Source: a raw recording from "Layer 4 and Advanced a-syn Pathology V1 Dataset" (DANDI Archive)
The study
Alpha-synuclein preformed fibrils, which seed Lewy-like aggregates, were injected into mouse primary visual cortex (V1), and neuronal calcium was imaged there in vivo: layer 4 at 3-6 months after injection, and a separate Thy1-jRGECO1a group at a later stage.

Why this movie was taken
It is one recording of many, not chosen for its content. Live Scnn1a-Cre:GCaMP8s mouse 1305, 5 months after injection; the file does not say whether it received fibrils or was a control. Two-photon imaging of one plane in V1. GCaMP8s, targeted mainly to layer 4 excitatory neurons, brightens when they fire; it does not label aggregates. Left: fluorescence at fixed contrast. Right: same field, dF/F against each pixel's 30th percentile in this clip, 0% (black) to +102% (white), dim pixels damped; fine speckle is noise and embossed edges are motion. The run is labelled DG, read as drifting gratings; stimulus times are not stored. Raw frames 386-985 of 1500 (10 Hz), 4 averaged per frame: 150 frames, 0.4 s apart, 0-59.6 s of clip time. Frames were rigidly aligned (largest shift 1 px) and smoothed; bleaching was not corrected. No scale; orientation may be rotated or mirrored.

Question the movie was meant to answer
Which labelled cells change in calcium signal during the visual stimulation run, when, and how are any changes distributed across cells and time?

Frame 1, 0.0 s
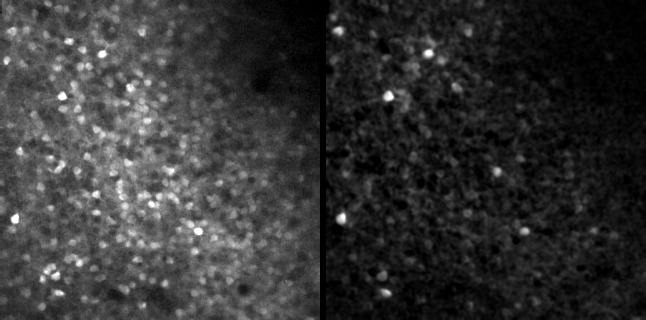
The system is the input layer of mouse primary visual cortex: densely packed layer 4 excitatory neurons, whose small somata crowd the plane amid a haze of labelled dendrites and axons. In mouse V1 generally, these cells receive thalamic input and recurrent excitation from their neighbours, and many fire preferentially to particular grating orientations or directions. Spikes open voltage-gated calcium channels, and calcium binding makes GCaMP8s brighten; the signal rises fast but outlasts the spikes, so each frame reports recent firing. The run asks which cells are recruited and when. In fibril-injected cortex, alpha-synuclein aggregation could alter excitability or synaptic drive, but this animal's treatment is unknown and aggregates are unlabelled.

At this moment activity is sparse. Fewer than ten somata stand strongly above their own baseline, scattered among quiet neighbours rather than forming a patch, and a few others are modestly raised. One highly active cell also shows signal in a thin process leaving its soma, probably a dendrite carrying calcium too. Most labelled cells are visible in fluorescence yet near baseline in dF/F, so resting brightness alone does not mean firing. Scattered activity fits selective visual responses or spontaneous firing; without stimulus times, one frame cannot separate them. The dim corner has too little signal to judge its cells.

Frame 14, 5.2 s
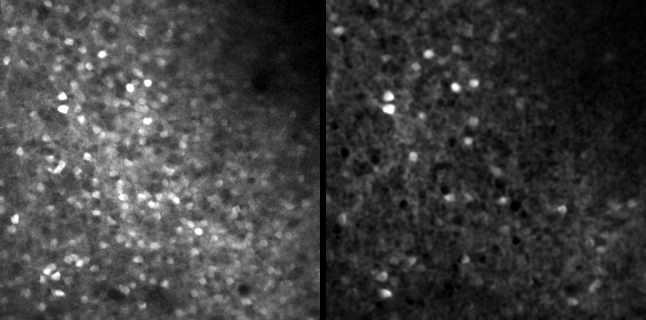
The active ensemble turns over: layer 4 neurons join and leave on their own schedules while the strongly active total stays small. Two nearby neurons in the upper part of the labelled field surge together between 1.6 and 2.0 s, one from an already raised level and the other from near baseline. The first then declines slowly, whereas its partner falls by 4.0 s and recovers by 4.8 s, so it has probably fired again. Shared tuning or common input could explain the joint surge, though one coincidence proves neither. Cells active at the start, including one at the left edge, have faded, probably because firing slowed and calcium was cleared. Another neuron dips, then recovers by 4.4 s; its immediate neighbour appears only at 5.2 s, rising within 0.8 s, which suggests a burst. Several cells on the lower far side jump from near baseline at the same moment, so this onset is shared beyond one neighbourhood. Two lower cells stay raised throughout.

The haze between somata also lifts around 1.6–2.4 s, flickers, sinks by 3.6–4.0 s, and lifts again at 5.2 s with those onsets. In other work neuropil in mouse V1 responds to gratings in a spatially coherent way (PMC5519560), so this may be shared input, but no stimulus can be assigned to it.

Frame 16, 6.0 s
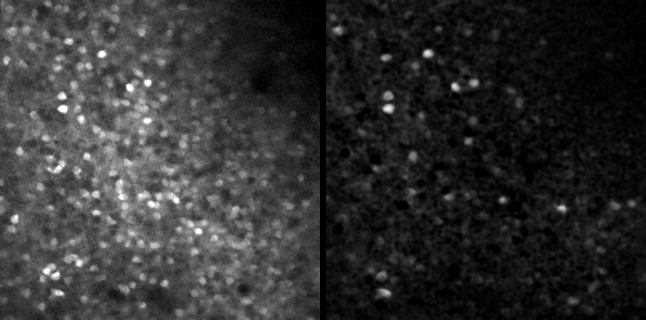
The shared component of activity subsides while a small set of layer 4 neurons stays active. The haze between somata drops steeply by 5.6 s and further by 6.0 s, especially around the upper and central cells, yet many bright somata remain. Diffuse input to the neuropil may have ended while calcium in strongly driven cells clears more slowly, or those cells may still be firing; slight axial motion could also contribute.

Individual cells diverge. Of the two adjacent neurons both bright at 5.2 s, one weakens by 5.6 s, while its partner stays high and declines only afterward. Neighbours active together therefore need not share the same firing history. Meanwhile, an upper neuron strengthens at 5.6 s and then eases, and another above the pair rises by 5.6 s and holds. Several lower far-side neurons, which had come on together at 5.2 s, climb on to a peak at 5.6 s; one stays raised at 6.0 s while two nearer the edge ease. Their common onset suggests shared input, and their different decays again fit cell-specific drive, although no stimulus can be assigned.

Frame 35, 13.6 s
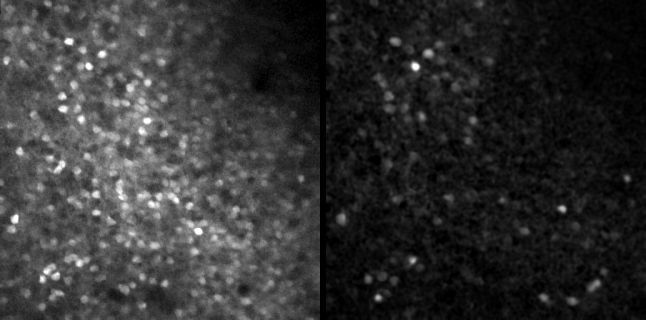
Layer 4 activity shifts between groups of cells, and individual neurons hold their signal for very different lengths of time. At 6.8–7.2 s the haze is nearly absent on the lower far side, while many scattered upper neurons are raised, and several more upper cells join around 8.0 s. By 9.6 s haze and somata on that far side have risen together, which fits renewed shared input there. Later haze is harder to read because embossed cell edges at 12.4 s indicate motion.

One lower-central neuron flares to its peak by 8.0 s, then loses about half its signal by 9.6–10.0 s. That decline is slower than GCaMP8s decay after gratings end in other work (median half-decay 0.14 s in V1, PMC10060165), so its firing probably tapered over about two seconds. In contrast, an upper neuron climbs from 7.2 s and stays bright through 13.6 s, and the far-side cell noted earlier fades, returns strongly by 9.6 s and weakens from about 13.2 s. Such plateaus outlast the flare, so these cells probably kept firing. The earlier upper pair declines overall. Selective tuning or spontaneous activity could produce this turnover; no stimulus can be assigned.

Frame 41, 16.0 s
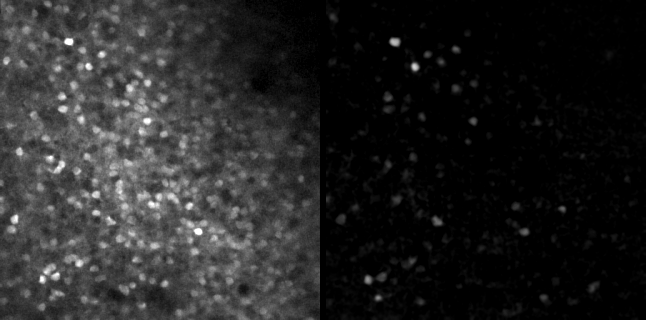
Layer 4 hands activity to new cells while the shared signal in the neuropil fades. In the upper group, the neuron that has been bright since about 7–8 s stays near its peak through 15.6 s and eases only at 16.0 s, so sustained or repeated firing is likelier than slow clearance after one burst. A neighbour loses signal steadily from 13.6 s, as expected if firing slowed and calcium was cleared. A second neighbour, only modestly raised until 14.8 s, jumps by 15.2 s, just as a smaller cell on the other side of the group appears. Their near-synchronous onset could reflect common input or similar tuning, but it is a single coincidence.

The far-side cell that was bright at 13.6 s and the lower far-edge cells fade, while a few central and lower cells become modestly raised. The haze is very low by 16.0 s, fitting reduced diffuse input. Its earlier swings are unreliable because motion embosses cell edges at 14.0 and 14.8 s, and a focus shift could contribute to the final drop.

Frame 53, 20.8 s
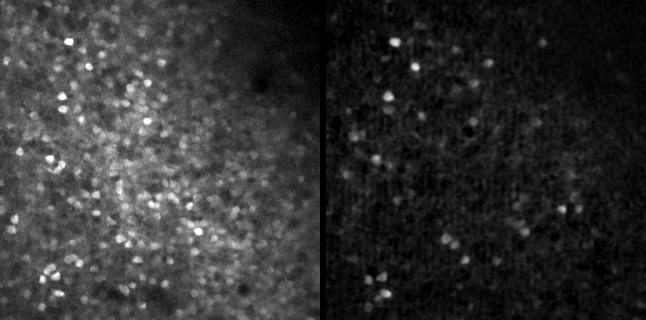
Layer 4 passes through a lull, then recruits neurons one after another and ends with a broader active set. By 16.8 s most raised cells and the haze have dimmed. The far-side neuron peaks around 17.2–17.6 s, together with a left-central cell that then fades. A modestly raised upper-left neuron jumps by 18.4 s and stays high through 20.0 s, while its touching neighbour remains weak; this favours cell-specific drive over a local tissue change. Below it, another cell appears at 18.4 s, weakens, and is strongest at 20.8 s. These staggered onsets fit different tuning or spontaneous bursts.

The uppermost neuron, which had jumped at about 15 s, stays raised. Its neighbour just below, the one bright since about 7–8 s, instead sinks to a low level by 18.8 s and recovers by 20.0 s, so its long plateau has ended and it probably fired again. Many cells rise at 20.0 s, and by 20.8 s several lower neurons, two of them adjacent, and a neighbour of the far-side cell have joined as the haze lifts broadly, possibly reflecting renewed shared input. The haze's collapse at 19.2 s coincides with motion-embossed edges, so it is not evidence that input stopped.

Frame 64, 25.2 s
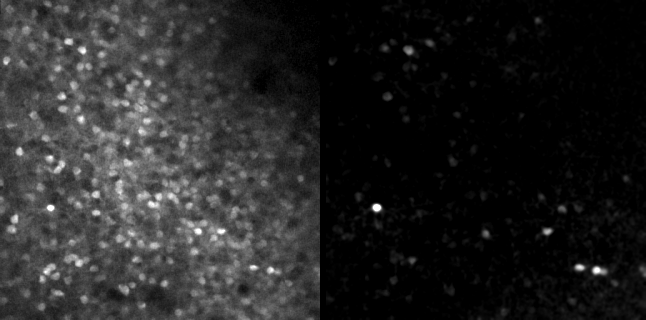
Layer 4 replaces one active ensemble with another. The upper neurons that dominated at 20.8 s, including the uppermost cell and its long-active neighbour, decline over about 22–23.6 s, and the lower-left cluster fades with them. This gradual, shared decay fits reduced firing followed by calcium clearance. The far-side neuron first strengthens at 21.6 s, then also falls.

New cells switch on much faster. Two neighbouring neurons near the lower far edge appear by 23.6 s, one leading the other, and both are strong by 24.0 s; signal extending beside the leader could be a process or an adjoining cell. Between 23.6 and 24.0 s a quiet left-central neuron jumps to one of the strongest signals in the plane, while two lower cells and an upper cell beside the faded one rise more modestly, peaking by 24.4–24.8 s. All remain raised at 25.2 s, though the modest ones are already easing. So many separate onsets within about half a second fit a common trigger; a change of stimulus could drive such a handover, but spontaneous bursts could too.

The haze has almost vanished by 25.2 s while these somata stay bright, so their firing does not simply follow the diffuse signal; a focus shift may contribute to that drop.

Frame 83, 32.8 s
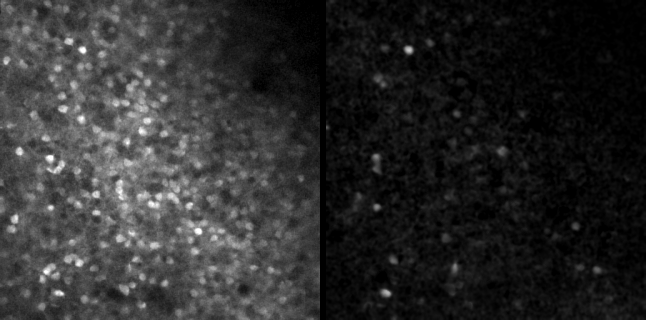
Layer 4 falls into another lull, then one upper neuron bursts while the previous ensemble slowly winds down. By 26.0–26.4 s the upper cell that had risen with the last ensemble is dim, but at 26.8 s it jumps within 0.4 s to the strongest signal in the plane, so it has fired anew. A close neighbour begins to rise with it, peaks later, around 28.4 s, and fades by 30.4 s, whereas the first cell stays strong through 31.6 s. Shared input may start both cells, with firing lasting longer in one.

The left-central neuron and the far-edge pair decline over several seconds, with small rebounds at 26.8 and about 29.2 s. In other work GCaMP8s signal in V1 halves in a fraction of a second after a grating ends (PMC10060165), so their firing probably tapers and partly resumes rather than stopping abruptly.

Around 28.4–29.6 s the haze lifts and several central cells become modestly raised, while a quiet far-side neuron flares at 29.6 s, possibly through shared input; most then fade. By 32.8 s two adjoining left-side cells and a lower-left cell are raised, leaving activity dispersed and weaker. No stimulus can be assigned.

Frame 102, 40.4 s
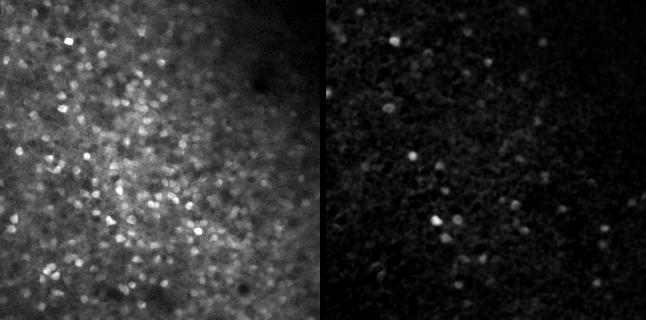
Layer 4 drops into its deepest lull so far, then recruits a largely new ensemble almost at once. A modest collective rise at 33.6 s, mainly in left and lower cells, fades first; by 36.0–36.4 s nearly all somata and the haze are at baseline. A drop this broad fits withdrawal of shared drive, though a focus shift could contribute.

The recovery is abrupt. By 36.8 s the haze lifts across the plane as a far-edge cluster and a central neuron come on, and by 37.2 s about twenty scattered neurons have risen, among them a left-central cell that peaks at 37.6 s. Onset across the plane within 0.8 s fits common input better than spread from neighbour to neighbour. At 38.0 s the haze has vanished and the far-edge cluster and central neuron are already falling. The collective rises near 29.6, 33.6 and 37.2 s come about 4 s apart, as a repeating external drive would produce.

A second, smaller wave follows: by 39.2 s the central neuron fires again and stays high, and an upper neuron joins with signal in a thin process, probably a calcium-carrying dendrite. By 40.4 s two close neighbours of the central neuron are raised and many scattered cells modestly so, perhaps through recurrent or common input.

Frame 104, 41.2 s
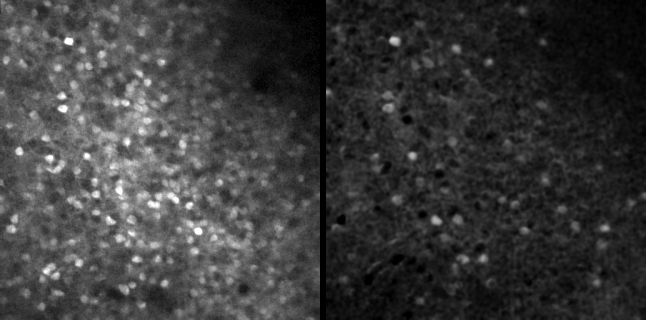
The layer 4 ensemble that rebuilt after the lull mostly persists over these 0.8 s, with a few new members. The uppermost active neuron stays strong, while the central and left-central neurons ease modestly, which could be the start of a decline as firing slows. In the upper-left group, the close neighbour of an already raised cell joins by 40.8 s and remains raised, and another upper neuron becomes distinct by 41.2 s. The staggered onsets fit cell-specific drive with some common input, but no stimulus can be assigned.

The haze lifts across nearly the whole plane by 41.2 s, about 4 s after the last large collective rise, which favours renewed shared input to the neuropil. A handful of somata drop sharply below baseline at the same time, and embossed edges appear around the lower-left cells. Tissue motion or a focus shift explains those few better than sudden silencing. Because the typical quiet soma brightens along with its surroundings rather than dimming, focus alone does not account for the plane-wide lift; the smallest somatic changes remain uncertain.

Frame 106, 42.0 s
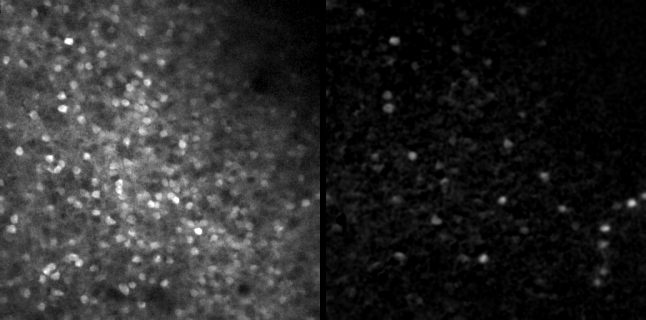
Layer 4 shifts its active set toward the far edge as the diffuse signal collapses. A neuron near that edge jumps by 41.6 s and stays strong at 42.0 s, while a second, already raised, strengthens with it. Several cells below them become distinct as well. These belong to the far-edge cluster that came on at 37.2 s, so neighbouring cells have been recruited together twice and probably share input or tuning. Three scattered neurons between this cluster and the centre also strengthen or emerge by 42.0 s, showing that recruitment is not confined to one patch.

Meanwhile the earlier ensemble weakens: the uppermost neuron and the upper-left pair ease but remain raised, and the central neuron falls toward baseline. Of two lower neighbours, one persists while the other fades, again favouring cell-specific firing histories.

The haze dims by 41.6 s and nearly vanishes by 42.0 s, which fits waning neuropil input. The few somata that had dropped below baseline mostly recover, so a small displacement had probably hidden them.

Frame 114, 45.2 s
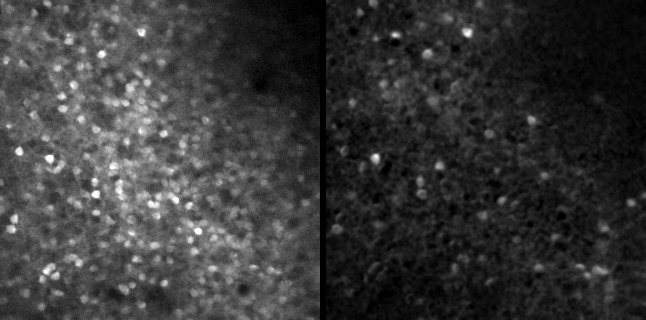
Layer 4 falls briefly to near-baseline, then a different ensemble rises. Between 42.4 and 43.6 s the haze and almost every soma dim together, leaving only faint traces of a left-central neuron and the far-edge cells, and of the upper-left pair, one of which first flares briefly at 42.8 s. This is deeper than the lull before 36.8 s. Embossed edges at 43.2 s show some motion, but the dimming is deepest at 43.6 s, when the tissue is back in register, so falling drive and calcium clearance probably account for much of it; slow loss of baseline fluorescence may add to it.

From 44.4 s new neurons emerge: one at the top, another just below it, and two around the left centre. The top cell and one left-central cell strengthen by 45.2 s, while the upper-left pair stays weak. A close pair near the centre and a row of lower far-side cells also become distinct as the haze lifts, about 4 s after its previous rise. Onset across separate regions fits renewed common input, perhaps to differently tuned cells, though no stimulus can be assigned. Dark patches beside several bright somata indicate displacement, so the weaker changes are uncertain.

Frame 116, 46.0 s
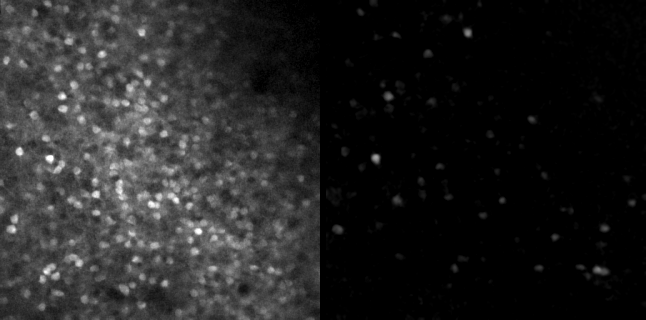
Layer 4 keeps the core of its new ensemble while the shared signal falls away. A left-central neuron remains the strongest cell through 46.0 s, and the top neuron eases but stays clearly raised, so both probably keep firing at a reduced rate. The neuron below the top cell and the close pair near the centre weaken from 45.6 s, which suggests a shorter response.

Recruitment has not stopped: an upper-left neuron, only weakly raised at 45.2 s, is strong by 45.6 s and stays raised as its surroundings dim, fitting a cell-specific burst. A lower-left-central cell also emerges then and remains. The far-side row stays active, though weaker.

The haze collapses between 45.6 and 46.0 s, when overall fluorescence falls by about 14%. Embossed edges and the dark patches beside bright cells disappear with it, so a small displacement has also ended. But quiet somata dim along with their surroundings, and GCaMP8s can decay this fast when firing stops (PMC10060165), so waning neuropil input is a likely part of the drop. The somata that survive it are the most reliable responders of this rise; no stimulus can be assigned.

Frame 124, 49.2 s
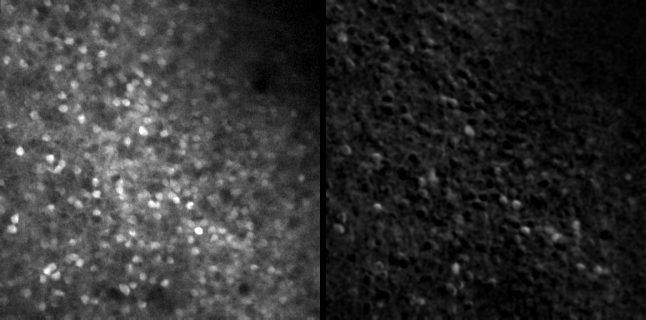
The layer 4 ensemble winds down almost completely, then different neurons begin to rise. From 46.0 to 47.2 s the left-central neuron, the top neuron and the upper-left neuron all fade to traces, while a weaker upper cell declines more slowly. This loss over more than a second is slower than GCaMP8s decay after gratings end in other work (PMC10060165), so firing in the strongest cells probably tapered after about 46 s. The haze had already gone, so the lull may reflect withdrawn drive, though focus could deepen it.

Recovery starts faintly. By 48.0 s a cell right of centre and some lower far-side cells are raised, and by 48.8 s a central-upper neuron, a close group left of centre and more far-side cells have joined. The central-upper neuron also brightens in fluorescence and stays bright at 49.2 s, supporting real firing. Renewed common input or spontaneous activity could recruit this set. The plane-wide haze returns at 49.2 s, again about 4 s after its last rise, which favours shared input. Strong embossing comes with it, so motion, not mass silencing, best explains the dark cells.

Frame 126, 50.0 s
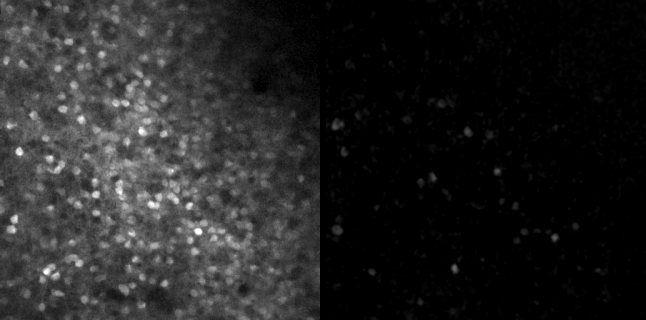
Layer 4 keeps a sparse core of the recovering ensemble as the diffuse signal drops away. The haze falls at 49.6 s and almost vanishes at 50.0 s, while embossing disappears and the dark somata return to baseline. The quick return supports motion as the cause of the apparent silencing at 49.2 s, whereas the haze loss may also reflect waning neuropil input.

The central-upper neuron strengthens by 49.6 s, then eases but stays raised, as do the group left of centre and a lower-central cell. Their survival after the motion clears supports real firing. Recruitment also continues: a neuron just right of centre is distinct by 49.6 s and persists, while one at the left edge becomes distinct as the haze drops, though it is only modestly raised. By contrast, a lower-left cell and the outermost far-side cells fade to traces, so their earlier signal was either brief or partly motion. Cell-specific drive fits this divergence, though no stimulus can be assigned.

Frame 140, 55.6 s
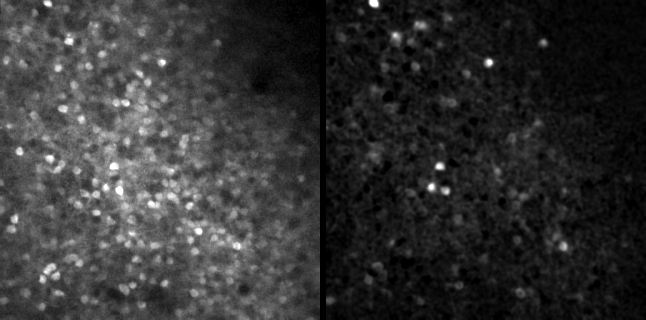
Layer 4 drops through another lull, its longest quiet stretch, then builds one of its stronger ensembles from a few cells. By 50.8 s the central-upper neuron is down to a trace and the left-edge neuron is only faintly raised, so their responses were brief. Scattered cells rise only modestly at 52.0–52.8 s, and a weak haze lift comes at 53.2 s.

Three close neighbours left of centre are weakly raised by 53.6 s. One leads at 54.8 s and all are strong by 55.6 s, the last having stayed weak until then. An upper neuron climbs alongside them to become one of the brightest, while a top-edge cell and a far-side cell surge mainly in the last 0.8 s. This build-up over about two seconds suggests accumulating spikes under sustained drive. The trio may share input or excite one another, while the distant cells favour broader common drive, from a stimulus or spontaneous activity.

The haze lifts at 55.6 s, and a few dark somata suggest a small focus shift, but the strongest cells were rising beforehand and brighten in fluorescence too, supporting real firing.

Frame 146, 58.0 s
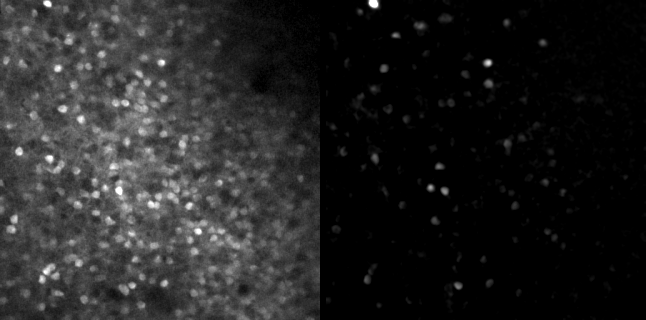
The strong layer 4 ensemble breaks up at cell-specific rates while weaker neurons join. In the trio left of centre, one neuron stays near peak through 56.8 s before declining, while another weakens from 56.0 s. The third dips by 56.8 s, then partly recovers from 57.2 s and holds at 58.0 s, probably by firing again. Close neighbours that rose together therefore do not share one firing history, which argues against tightly locked mutual excitation. The far-side neuron fades markedly by 56.4 s, whereas the top-edge cell remains intense throughout and the bright upper neuron eases mainly at 58.0 s, so those two probably kept firing.

A cell below the trio emerges by 56.4 s, a lower-central neuron builds through 57.6 s, and a neighbour of the upper neuron appears by 57.6 s; at 58.0 s all remain raised, the first two more weakly. The haze has nearly vanished then, fitting reduced neuropil input. Embossing at 56.0 and 57.2 s marks the strongest motion of the clip, so small changes in those two frames are unreliable. The surviving somata are the better evidence of firing.

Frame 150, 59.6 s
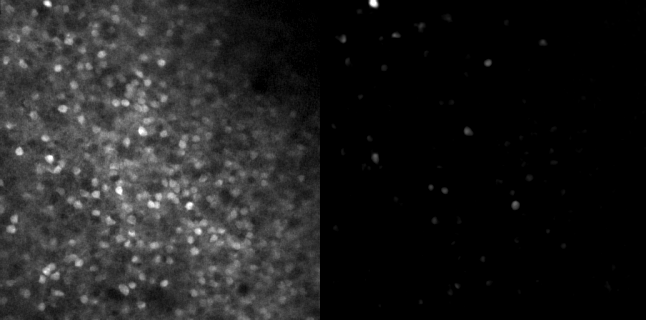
Layer 4 ends the clip by winding down most of its ensemble while a few neurons fire anew. One trio member fades to near baseline by 58.4 s and the other two decline more slowly. The bright upper neuron eases but outlasts the neighbour that had joined it, and the lower-central neuron also fades. Only the top-edge cell stays intense throughout, so it probably keeps firing.

By 58.8 s a neuron just above centre switches on, brightening in fluorescence too, and a left-side cell and one below and right of centre strengthen. All three remain raised at 59.6 s, but the left-side cell's neighbour appears and fades within about a second, suggesting a briefer burst. The haze lifts only slightly at 58.8 s.

Across the minute, activity stays sparse and scattered, with rotating membership, while the haze and the number of active cells rise together about every 4 s. That regular beat fits shared input timed from outside, probably the visual display, acting on cells that respond selectively. Without stimulus times it does not establish grating tuning, and no alpha-synuclein effect can be inferred.

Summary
Layer 4 excitatory neurons turn thalamic and recurrent input into spikes; the resulting calcium entry brightens GCaMP8s, which lags slightly behind firing. Throughout the minute, a sparse, scattered minority of neurons is active, at most about 36 of roughly 250 candidate cells at once, and its membership keeps changing. Scattered cells are raised at 0 s. Upper cells dominate around 8–22 s; one holds a plateau from about 9 to 15.6 s, sinks by 18.8 s, fires again by 20 s and declines near 22–24 s. Left-central and far-edge neurons switch on at 23.6–24.0 s, and an upper neuron bursts at 26.8 s. Activity drops broadly at 36.0–36.4, 43.2–43.6, 46.8–48.4 and 50.4–51.6 s, each time followed by partly different cells. The most abrupt recruitment is at 36.8–37.2 s, when about twenty scattered neurons rise together; another strong ensemble builds over about two seconds to 55.6 s, then decays cell by cell, leaving a top-edge neuron intense at 59.6 s. Neighbours often start together but fade separately, which fits partly shared input with cell-specific firing. The neuropil haze and the number of active cells rise together about every 4 s.

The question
The movie answers this partly. It shows clearly which cells change and when: scattered neurons across the plane brighten in turn, many within 0.4–1.2 s, and stay raised from about a second to well over ten. Small local groups occur, such as the far-edge cluster at 37.2 and again at 42.0 s and the trio at 55.6 s, but no patch stays dominant. The frames at 0.0, 16.0, 41.2 and 59.6 s show the turnover. Dark somata at 41.2 and 49.2 s are mostly motion, so weak changes are uncertain, but the haze rises there are not explained by motion alone. Whole-plane fluorescence also falls by about 10% over the minute, which makes early cells look slightly more raised and late ones quieter. The 4 s beat suggests the display paces part of the activity, but without stimulus times individual grating responses cannot be separated from spontaneous activity, and the unknown treatment rules out any conclusion about alpha-synuclein.

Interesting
1. Some neurons are recruited again. The uppermost cell strong at 16.0 s is strong again at 41.2 s, and the cell just above centre is raised at 49.2 and 59.6 s. Repeated preferred stimuli or intrinsically high excitability could explain this. Confidence is high for recurrence, low for cause. Test: align to grating times and compare with grey-screen recordings.

2. Response durations differ widely, even between neighbours. This may reflect different tuning, recurrent drive or calcium buffering; altered excitability is possible but untested here. Confidence is high for the difference, low for mechanism. Test: infer spikes, record targeted cells electrically, and compare fibril and control mice by blinded analysis.

3. The haze and the summed activity of somata follow a cycle of about 4.0 s, clearest at 33.6, 37, 41.2, 45.2 and 49.2 s, whereas tissue displacement does not. Three of four other grating runs checked carry a similar beat in the haze, and in another run of this mouse at the same age it falls at the same point of the cycle counted from the start of recording. In other work V1 neuropil responds to gratings more reliably than single cells (PMC5519560), so a repeating stimulus is the likely pacemaker; running, arousal or an imaging fluctuation locked to the display are alternatives. Confidence is high for the rhythm, moderate for a visual cause. Test: align to the stimulus log, record running and pupil size, and repeat with a grey screen and a calcium-insensitive marker.

